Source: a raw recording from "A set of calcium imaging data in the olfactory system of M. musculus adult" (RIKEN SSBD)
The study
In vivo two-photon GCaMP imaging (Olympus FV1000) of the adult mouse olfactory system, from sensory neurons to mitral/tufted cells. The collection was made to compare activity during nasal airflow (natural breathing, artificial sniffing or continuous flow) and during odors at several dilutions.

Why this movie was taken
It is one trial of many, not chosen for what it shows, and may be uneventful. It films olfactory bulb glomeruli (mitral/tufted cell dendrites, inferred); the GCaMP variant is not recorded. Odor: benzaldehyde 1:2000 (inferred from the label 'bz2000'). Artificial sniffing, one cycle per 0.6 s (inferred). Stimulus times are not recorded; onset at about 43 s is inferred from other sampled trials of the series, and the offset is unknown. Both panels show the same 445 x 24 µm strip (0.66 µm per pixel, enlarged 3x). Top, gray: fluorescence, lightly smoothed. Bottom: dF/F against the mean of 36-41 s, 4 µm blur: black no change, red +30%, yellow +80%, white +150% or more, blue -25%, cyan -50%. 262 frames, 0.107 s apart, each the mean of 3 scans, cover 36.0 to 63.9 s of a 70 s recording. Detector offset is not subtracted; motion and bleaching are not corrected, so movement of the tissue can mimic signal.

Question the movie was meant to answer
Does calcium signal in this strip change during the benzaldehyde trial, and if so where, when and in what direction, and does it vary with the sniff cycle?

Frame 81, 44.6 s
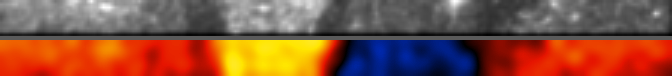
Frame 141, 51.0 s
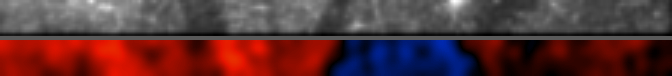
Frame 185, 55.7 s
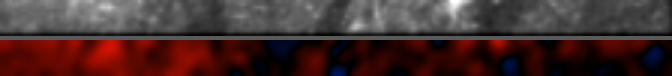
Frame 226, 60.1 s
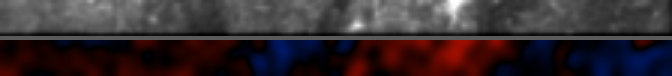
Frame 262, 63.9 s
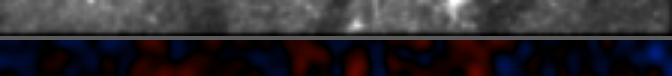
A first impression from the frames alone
After-effects of opposite sign in adjacent glomeruli after odor offset. Seen: the excited middle glomerulus drops to about 10% below its mean by 55.9 s and stays low on average for about two seconds with its swing intact. Its suppressed neighbour returns above its mean within the same sniff and rides about 8% high by 58-59 s. The two territories are therefore inverted relative to the odor period. Inference: release from inhibition on one side and adapted receptors or lingering inhibition on the other could reset contrast between glomeruli. An intact swing in the undershooting glomerulus argues against simple loss of airflow drive and suggests a subtractive offset.

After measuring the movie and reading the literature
Opposite after-effects in two glomeruli after odor
In one trial, after the odor appeared to end, a smell-processing unit that it had excited dipped below rest for about two seconds, while a neighbour that it had suppressed rose above rest for six seconds or more.

What cannot be tested comes first: there is one odor trial, no recorded odor offset or airflow, no sensory-axon movie and no calcium-insensitive channel. Cause and mechanism are therefore untested.

In this trial the odor excites the middle glomerulus and suppresses its right-hand neighbour, whose sniff-locked swing halves. The response ends near 55.4 s. The middle glomerulus then sits about 10% below its pre-odor mean for three sniffs and recovers. The neighbour regains full swing, its mean passes baseline by the second sniff, peaks 12-13% high at 58-59 s and is still 5-8% high at 63 s. Both signs hold for every gamma, detector offset and baseline tried, though removing a pre-odor trend shrinks the dip to 6.6%. Frame averaging (three scans) and blur cannot create opposite changes lasting many sniffs. The uncorrected baseline, the narrow single-plane strip and its excerpting could alter their size. Lateral movement was about 0.1 µm and unchanged at offset.

Some evidence points the other way. Only 2 of 4 regions show a clear opposite after-effect. The excited left region stays raised, and the right one is marginal. The dark gap beside the neighbour remains about 10% raised, and the neighbour's rise is largest on that side, so slow or out-of-focus signal may add to it. The fast switch and doubled swing are harder to explain that way.

The proposed push-pull reset is weak: the dip is nearly over while the rebound still rises. In the airflow trial of the same strip, both glomeruli are excited and both then fall 14-19%, which suggests that the sign follows each one's own response. But the second was already declining, and extrapolating that decline reverses the result, so this is a hint. An intact swing in the dip is compatible with a subtractive offset, but three cycles cannot establish it.

The simplest reading is an odor OFF response in these two glomeruli: adaptation or lingering inhibition after excitation, rebound after suppression. PMC8059884 makes an origin in sensory input plausible; release from lateral inhibition is possible and undemonstrated.

The kind of result is in print. PMC13066794 reports inverted post-odor responses in mouse mitral/tufted glomeruli, including both signs, and links them to contrast between successive odors. What remains here is sniff-by-sniff detail and an airflow comparison, one trial each. The source paper could not be read.

Repeats with recorded odor offset and flow, plus axon imaging, would decide it.

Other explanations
1. Contrast reset by lateral inhibition between these two neighbours (about 15%). For: opposite signs; halved swing in the suppressed one. Against: the undershoot is largely over by 57.3 s while the neighbour peaks at 58-59 s. Inhibition was not measured.

2. Inherited from sensory input: receptor adaptation in one, relief of receptor inhibition in the other. Not exclusive with the best explanation; about 35% as its mechanism. For: PMC8059884 reports that mitral/tufted suppression usually accompanies reduced glutamate input. Untested here: no axon movie.

3. Nasal airflow change at odor offset (about 10%). Both glomeruli are excited by airflow in the companion trial, so one change should move both the same way; they move oppositely. Flow was not recorded.

4. Motion, focus, slow baseline drift or out-of-focus neuropil (about 20%, mainly for part of the amplitudes). For: gap tissue stays +9 to +23%; the neighbour's rise grows towards the dark gap; trend removal shrinks the dip to -6.6%; right drifts to about -6% by 63 s. Against: lateral shift is stable across offset; the neighbour switches from -11% to +5% within about a second, bounded by the glomerulus; its swing doubles at once, which drift cannot do.

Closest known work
PMC13066794 (opened) is nearest: mitral/tufted glomerular dendrites in Thy1-GCaMP6f mice. Same: post-odor patterns inverted relative to odor patterns (median angle 123.8 degrees), suppression of glomeruli after offset and rebound excitation after suppression named explicitly, contrast enhancement proposed and tested. Differs: hundreds of glomeruli, 5 s odors, no artificial sniffing in the passages read, contrast tested between sequential odors. Left as new here: only the sniff-by-sniff split of mean and swing, and the airflow comparison, in one trial each.

PMC8059884 (opened, passages): mitral/tufted suppression usually matched by suppressed glutamate input; no rebound result was returned.

PMC13116878 (opened, passages): airflow and other inputs set basal glomerular activity; no matching after-effect passage.

PMC6397952 (not opened, abstract only): ON/OFF-like mitral/tufted responses to concentration change across sniffs.

PMC3578271 (not opened, abstract only): juxtaglomerular neurons coding odor offset.

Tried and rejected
Lateral drift: about 0.1 µm, unchanged at offset. Rebound only in bright structures: dim neuropil rebounds too. Whole-field inversion: near-zero correlation with the late-odor map; only the onset map is inverted. A rule for all glomeruli: fails in left and right. Gamma, detector offset or baseline choice as the cause: the odor-trial signs hold in all 18 combinations. Trend removal: keeps the odor-trial signs in the windows claimed, makes right more negative (-3.6 to -9.0%), and reverses the airflow-trial sign in the second glomerulus. The raised gaps are unexplained. A check crashed after the strip comparison and was rerun as; a check output was cut off, so airflow values come from checks.

